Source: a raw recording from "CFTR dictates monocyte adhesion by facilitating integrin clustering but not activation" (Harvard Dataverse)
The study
The authors examine how the chloride channel CFTR, mutated in cystic fibrosis, bears on monocyte adhesion and on integrins, the adhesion receptors. This flow assay compares monocytes with or without the chemokine CCL2 and with 0, 10 or 50 µM CFTR inhibitor.

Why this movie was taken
It is one of many fields in that comparison, here 50 µM inhibitor (compound and timing not recorded) and no CCL2 (inferred from the folder label). 'Adherence' names the assay, not what each cell does. The monocytes' source is not recorded; other folders use human blood monocytes. The paper describes a chamber coated with P-selectin and ICAM-1. Greyscale is transmitted light with DIC-like relief; nothing is fluorescently labelled, so integrins cannot be seen. The dark band at the top appears to be the channel wall. Flow runs right to left (inferred). One panel, 30 raw frames, 0.1 s apart (inferred), 0 to 2.9 s; about 0.97 µm per pixel (inferred), field about 500 µm wide. Contrast is fixed, with no registration or shading correction. Shear stress and time since flow began are unknown, and cell density differs between fields.

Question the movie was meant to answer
How do monocytes treated with CFTR inhibitor, without CCL2, behave on the coated surface under flow?

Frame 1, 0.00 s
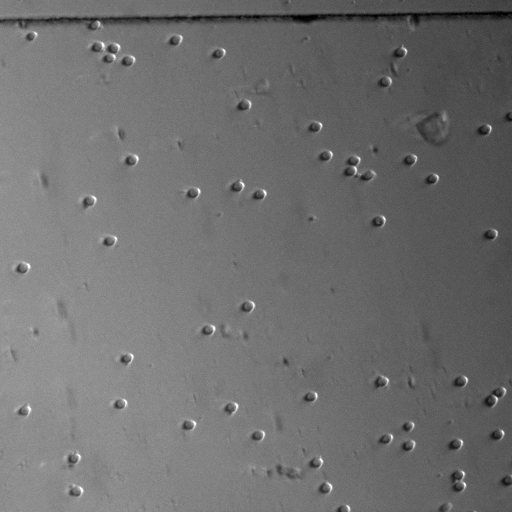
These are monocytes in a flow chamber that imitates an inflamed vessel wall. In this kind of assay, P-selectin on the surface captures passing cells through PSGL-1 on their microvilli, and these bonds form and break fast enough to let the cells roll. Firm arrest usually needs the β2 integrins LFA-1 and Mac-1 to bind ICAM-1 strongly, a switch that CCL2 can trigger through its receptor CCR2. How CFTR enters this step is debated: loss of CFTR has been tied to weak chemokine-driven adhesion, and work in CFTR-deficient monocytes places the fault in integrin clustering with activation intact (PMC13685610). Here CFTR is inhibited and CCL2 is absent, so the movie probes behaviour without that added trigger, and the cells might be expected to roll more than arrest.

More than fifty monocytes lie scattered across the field, mostly single with a few pairs and small groups. They are compact and about 12 µm across, nearly all of them round. One faint, flattened body about 30 µm wide may be a spread cell or debris. Most monocytes share one sharp focal plane, which suggests they are at or close to the coated surface. One frame cannot separate rolling from arrested cells, since both can look round, nor exclude slow drift without bonds. Displacement along the flow, cell by cell, will decide, though it cannot identify the receptor responsible.

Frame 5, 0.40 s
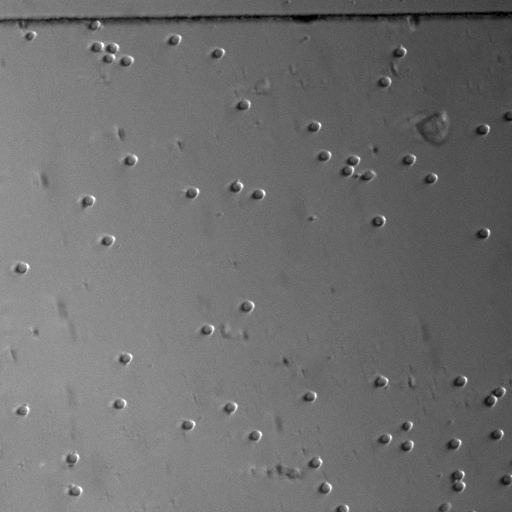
Most of the monocytes are rolling slowly rather than standing still. They creep downstream by about 1 µm in 0.4 s, roughly 2 to 3 µm/s, while marks on the surface stay put, so this is not stage drift. A faint streak, probably an unbound cell at unknown height, crosses the whole 500 µm field within two frames near 0.3 to 0.4 s, at least a thousand times faster than the rolling cells. Such slow travel therefore suggests that bonds are holding the cells, first of all P-selectin with PSGL-1. ICAM-1 may add drag, since in neutrophils P-selectin binding alone extends β2 integrins enough to slow rolling (PMC9692129). Rotation cannot be resolved.

The cells do not share one speed. One monocyte toward the upstream edge covers about 7 µm, slowly at first and then near 20 µm/s, as if some of its bonds had let go. In the upper cluster, one cell advances 2 to 3 µm, twice as far as its touching neighbour, while a slightly angular cell beside them does not move, which points to bond differences between individual cells. Two others, a round cell about 50 µm from the angular one and a cell against the channel wall, also show no measurable travel, but 0.4 s is too short to tell arrest from a pause. Nothing here isolates the inhibitor's effect.

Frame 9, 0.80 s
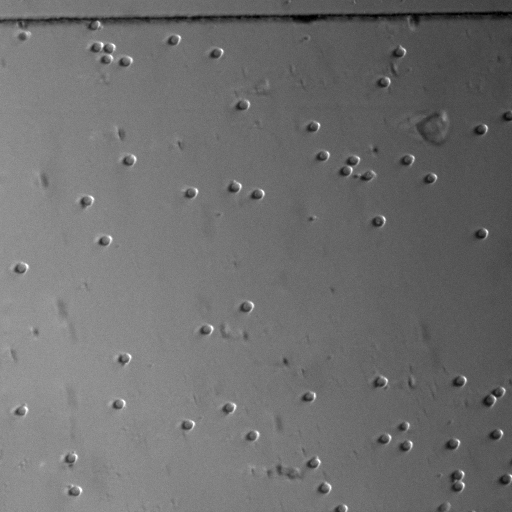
Most monocytes keep rolling at the same slow pace, about 0.5 to 1.5 µm in 0.4 s, so the creep is sustained and bonds are probably being replaced about as fast as they break.

One monocyte near the channel wall, at the downstream end, shows that balance failing. It barely moves for about 0.2 s, begins to slip and soften by 0.7 s, then jumps 4 to 5 µm in the last 0.1 s. Its holding bonds probably broke, and the softness could mean lift-off or just motion during the exposure; whether it is recaptured is not yet visible. Toward the upstream edge no cell now moves near 20 µm/s, so the earlier fast monocyte has slowed, as rebinding would explain. In the group beside the channel wall, two touching cells each step about 1 µm in the same 0.1 s, perhaps because one pushes or drags the other.

Three cells, the angular one, the round one about 50 µm from it and the one against the channel wall, still show no measurable travel after 0.8 s. That makes a brief pause less likely but does not prove integrin-mediated arrest. No cell visibly spreads.

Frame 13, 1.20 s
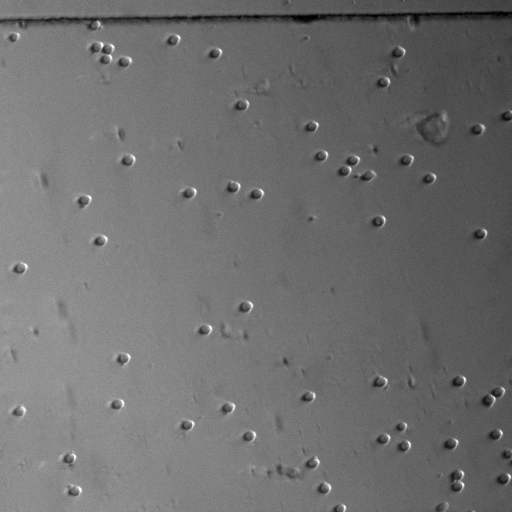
The monocyte that broke loose near the channel wall has been caught again, which makes this detachment a skip within rolling rather than a loss from the surface. It travelled another 7 µm in the first 0.1 s, still blurred, then slowed sharply over the next 0.1 s. It has hardly moved since and is sharp again, probably because new P-selectin bonds formed a little over one cell diameter from where the old ones failed.

At the upstream edge the surface takes hold of a new cell. It is absent at 0.9 s, a faint smear at 1.0 s and a sharp cell at the same place at 1.1 s, after which it advances only about 1 µm in 0.1 s. A fast-moving cell was therefore braked within about 0.1 s; whether it came from the free stream or had just slipped loose beyond the field is not visible.

Most other cells keep creeping about 0.5 to 1.5 µm in 0.4 s. One lone cell in the downstream half moves faster but fairly evenly, near 11 µm/s without a large jump, so it may simply be held by fewer bonds at a time.

The angular cell and the round cell about 50 µm away remain still at 1.2 s. Firm arrest is increasingly plausible for these few, though integrin use remains unproven.

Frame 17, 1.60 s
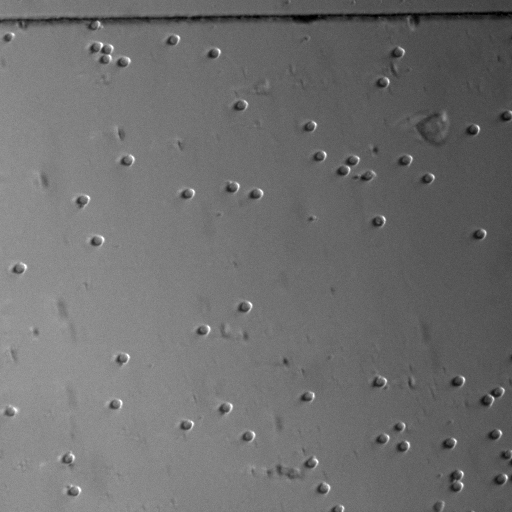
The monocytes are mostly still rolling slowly, about 0.5 to 1.5 µm in 0.4 s, but a few show how unevenly their bonds hold. One lone cell at the downstream edge advances about 8 µm in stop-start steps, slowing in mid-interval and then covering roughly 4 µm in the last 0.1 s. It softens only slightly and stays round, so it probably lost some bonds and slid or rolled forward with little lift-off. The smaller monocyte near the channel wall, the one recaptured earlier, moves on another 5 µm, so recapture returned it to rolling rather than arresting it. Upstream, a cell travels 4 to 5 µm fairly steadily, which suggests fewer bonds at a time rather than sudden failure.

The angular cell, the round cell about 50 µm from it and the cell against the channel wall still show no measurable travel. They are the only three of more than fifty that have not moved. Holding through 1.6 s strengthens the case for arrest, but strong selectin binding could also account for it. No cell visibly spreads.

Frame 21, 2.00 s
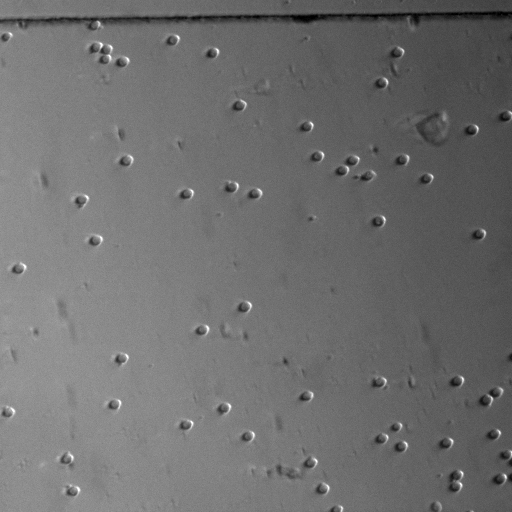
No monocyte makes a sudden multi-micrometre jump over this interval, so bonds are probably breaking and re-forming without complete release. The cells are not slower, though: most advance about 0.5 to 1.5 µm, and nine of the fifty-odd cover more than 2 µm in small steps. The lone downstream-edge cell that had moved in stop-start steps and the smaller cell near the channel wall both slow to roughly 2 to 3 µm in 0.4 s, as expected if each has regained bonds.

Speed still differs between close neighbours. In a loose group of three toward the upstream side, the smallest cell travels about 3 µm, most of it in the first 0.2 s, while the others cover about 2 and 1 µm. Since a smaller cell should feel less drag, weaker or fewer bonds, perhaps from less PSGL-1, are a plausible reason. A single cell just upstream of the trio is among the fastest, at 3 to 4 µm in even steps. The edges of a couple more cells are entering slowly from upstream.

The angular cell and the round cell about 50 µm away have now held for 2.0 s, still without visible spreading. They remain a minority.

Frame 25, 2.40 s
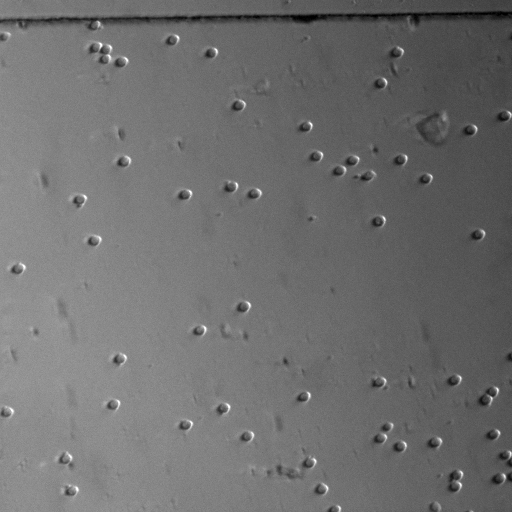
The quiet spell ends as two monocytes toward the upstream side partly lose their hold and are braked within a few tenths of a second, so the earlier absence of jumps was probably chance rather than a settling of the whole population. A single cell covers about 11 to 12 µm, over half of it in one 0.1 s step, then slows through shorter steps to about 1 µm in 0.1 s. Just downstream, the smallest cell in the loose trio goes next: it advances about 8 µm, 3 µm of it in one step, blurs briefly, and is sharp again by the end, now almost touching its neighbour. This cell was already the fastest of the three, which fits the idea that it holds on by few bonds, so that partial failure releases it.

In a touching pair near the upstream edge, the rear cell slips forward about 3 to 4 µm against its nearly still partner. Most other cells still creep about 0.5 to 1.5 µm. The small cell near the channel wall softens in the last frame, as it did when it broke loose before. The angular cell and the round cell about 50 µm away remain put at 2.4 s, without spreading.

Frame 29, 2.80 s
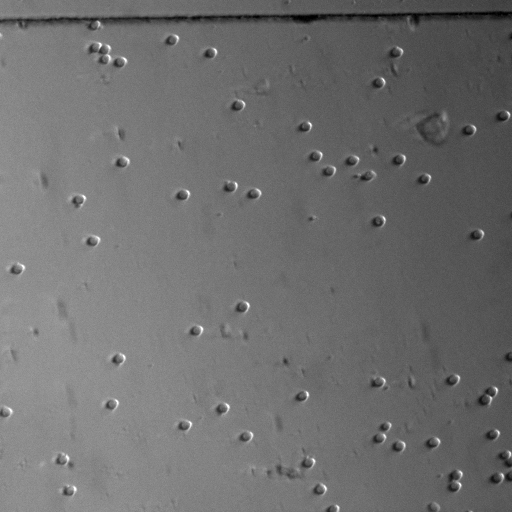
One monocyte beside the angular cell partly loses its hold and is braked over a few tenths of a second, while most others keep creeping about 0.5 to 1.5 µm. It covers about 10 µm: 5 µm with blurring in the first 0.1 s, then steadily shorter steps down to about 6 µm/s, sharp again. Such graded braking suggests bonds re-formed one after another rather than in a single catch. The angular cell beside it does not move and the round cell it had been nearly touching advances less than 1 µm, so release depends on each cell's own bonds rather than on a surge of flow. The separate round cell about 50 µm away has also held for 2.8 s without spreading.

The small cell near the channel wall, softened at the start of the interval, skips again: it moves about 5 µm in the first 0.1 s, slows to about 1 µm in each of the next steps, and has almost left the field by 2.8 s. The same cell has thus lost and regained its hold at least twice. The smallest cell of the trio has settled back to under 2 µm. Overall, these inhibitor-treated monocytes without CCL2 mostly roll slowly with occasional skips, and few stay put. Whether the inhibitor contributes needs the untreated fields.

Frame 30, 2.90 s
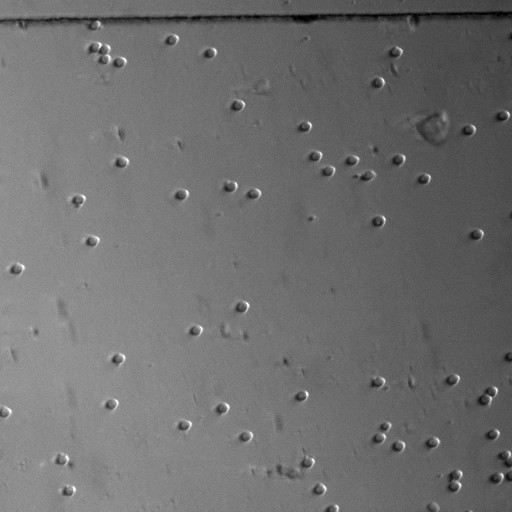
The monocytes keep rolling slowly through this last 0.1 s. None makes a multi-micrometre jump, and most shift by about 0.2 µm, too little to judge any one cell's speed. The largest step, about 1 µm, belongs to one cell in the downstream half; a few others, including one about to leave the field, move 0.6 to 0.7 µm, and all stay sharp. The small cell near the channel wall is now out of view. The angular cell shows no measurable travel and no visible spreading.

Across 2.9 s, bonds seem to be replaced fast enough to keep most cells slow, and the releases seen to stop within the field were brief and followed by renewed holding. That pattern fits selectin-supported rolling, possibly slowed further by partly extended β2 integrins on ICAM-1, with little sign of widespread firm arrest. The few stationary cells could be integrin-arrested or just strongly held by selectin. Because CCL2 is also absent, this field cannot show whether CFTR inhibition limits arrest; that needs inhibitor-free fields and fields with CCL2, compared over longer tracks.

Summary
Monocytes in this chamber are pushed downstream by flow and held back by short-lived adhesive bonds, probably P-selectin with PSGL-1, since the coating and slow travel fit that pair. In neutrophils, P-selectin also partly activates β2 integrins, which slow rolling on ICAM-1 (PMC9692129), so they may help here. Rolling continues while new bonds replace broken ones. Firm arrest usually needs strongly bound β2 integrins, which cannot be seen here.

From 0 to 2.9 s most cells stay round and creep about 1 µm per 0.4 s, while marks on the surface stay fixed. Faint streaks that cross the field within two frames are probably unbound cells, over a thousand times faster. Holding sometimes fails locally: one cell near the channel wall skips between about 0.6 and 1.0 s, is braked, skips again after 2.4 s and leaves by 2.9 s. A new cell is braked at the upstream edge near 1.0 s. Upstream cells lunge between 2.0 and 2.4 s, and a neighbour of the angular cell moves about 10 µm between 2.4 and 2.8 s, slowing in steps. Only three of about 55 tracked cells, including the angular one, do not move, and no cell visibly spreads.

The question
Under 50 µM inhibitor without CCL2, most monocytes roll slowly, at a median near 2.6 µm/s, with occasional skips followed by renewed holding, and very few stay put. The 0, 0.8, 1.6, 2.4 and 2.9 s frames show this as steady downstream displacement, against none for the angular cell.

The movie answers the question partly. It describes behaviour clearly over 2.9 s, but that is too short to separate lasting arrest from a long pause, and shear is unknown. Two companion fields without inhibitor or CCL2 creep at similar medians, near 3 µm/s, so slow rolling is not peculiar to the inhibitor, while most cells in one field with CCL2 and 10 µM inhibitor stay still. Single fields at different cell densities cannot establish an inhibitor effect; that requires replicated fields tracked longer. Receptor identity is inferred from the coating.

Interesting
First, neighbours under presumably similar flow differ greatly: total travel ranges from none to over 20 µm. I am confident of the spread, but not its cause. PSGL-1 density, monocyte subset, cell size or patchy coating could explain it. Tracking cells stained for PSGL-1, CD14 and CD16 on a surface with mapped P-selectin would separate these.

Second, the cell released after 2.4 s slows in steps. Sequential bond formation or a stretching membrane tether could do this. The braking is certain, about 5, 3, 1 and 0.6 µm in successive 0.1 s steps, but the mechanism is a guess. Faster imaging with a membrane dye, with and without PSGL-1 blockade, would test it.

Third, rotation is not resolved: most cells that travel 10 µm or more look nearly unchanged, though rolling without slip should turn them by a quarter turn or more. Relief shading may hide this, so rolling and dragging cannot be told apart. Several cells carry small bumps, perhaps blebs or platelets, but one dark spot beside a bumped cell stays fixed on the surface as the cell moves on. Beads or a patchy membrane label would show rotation, and CD41 and annexin V staining would identify the bumps.

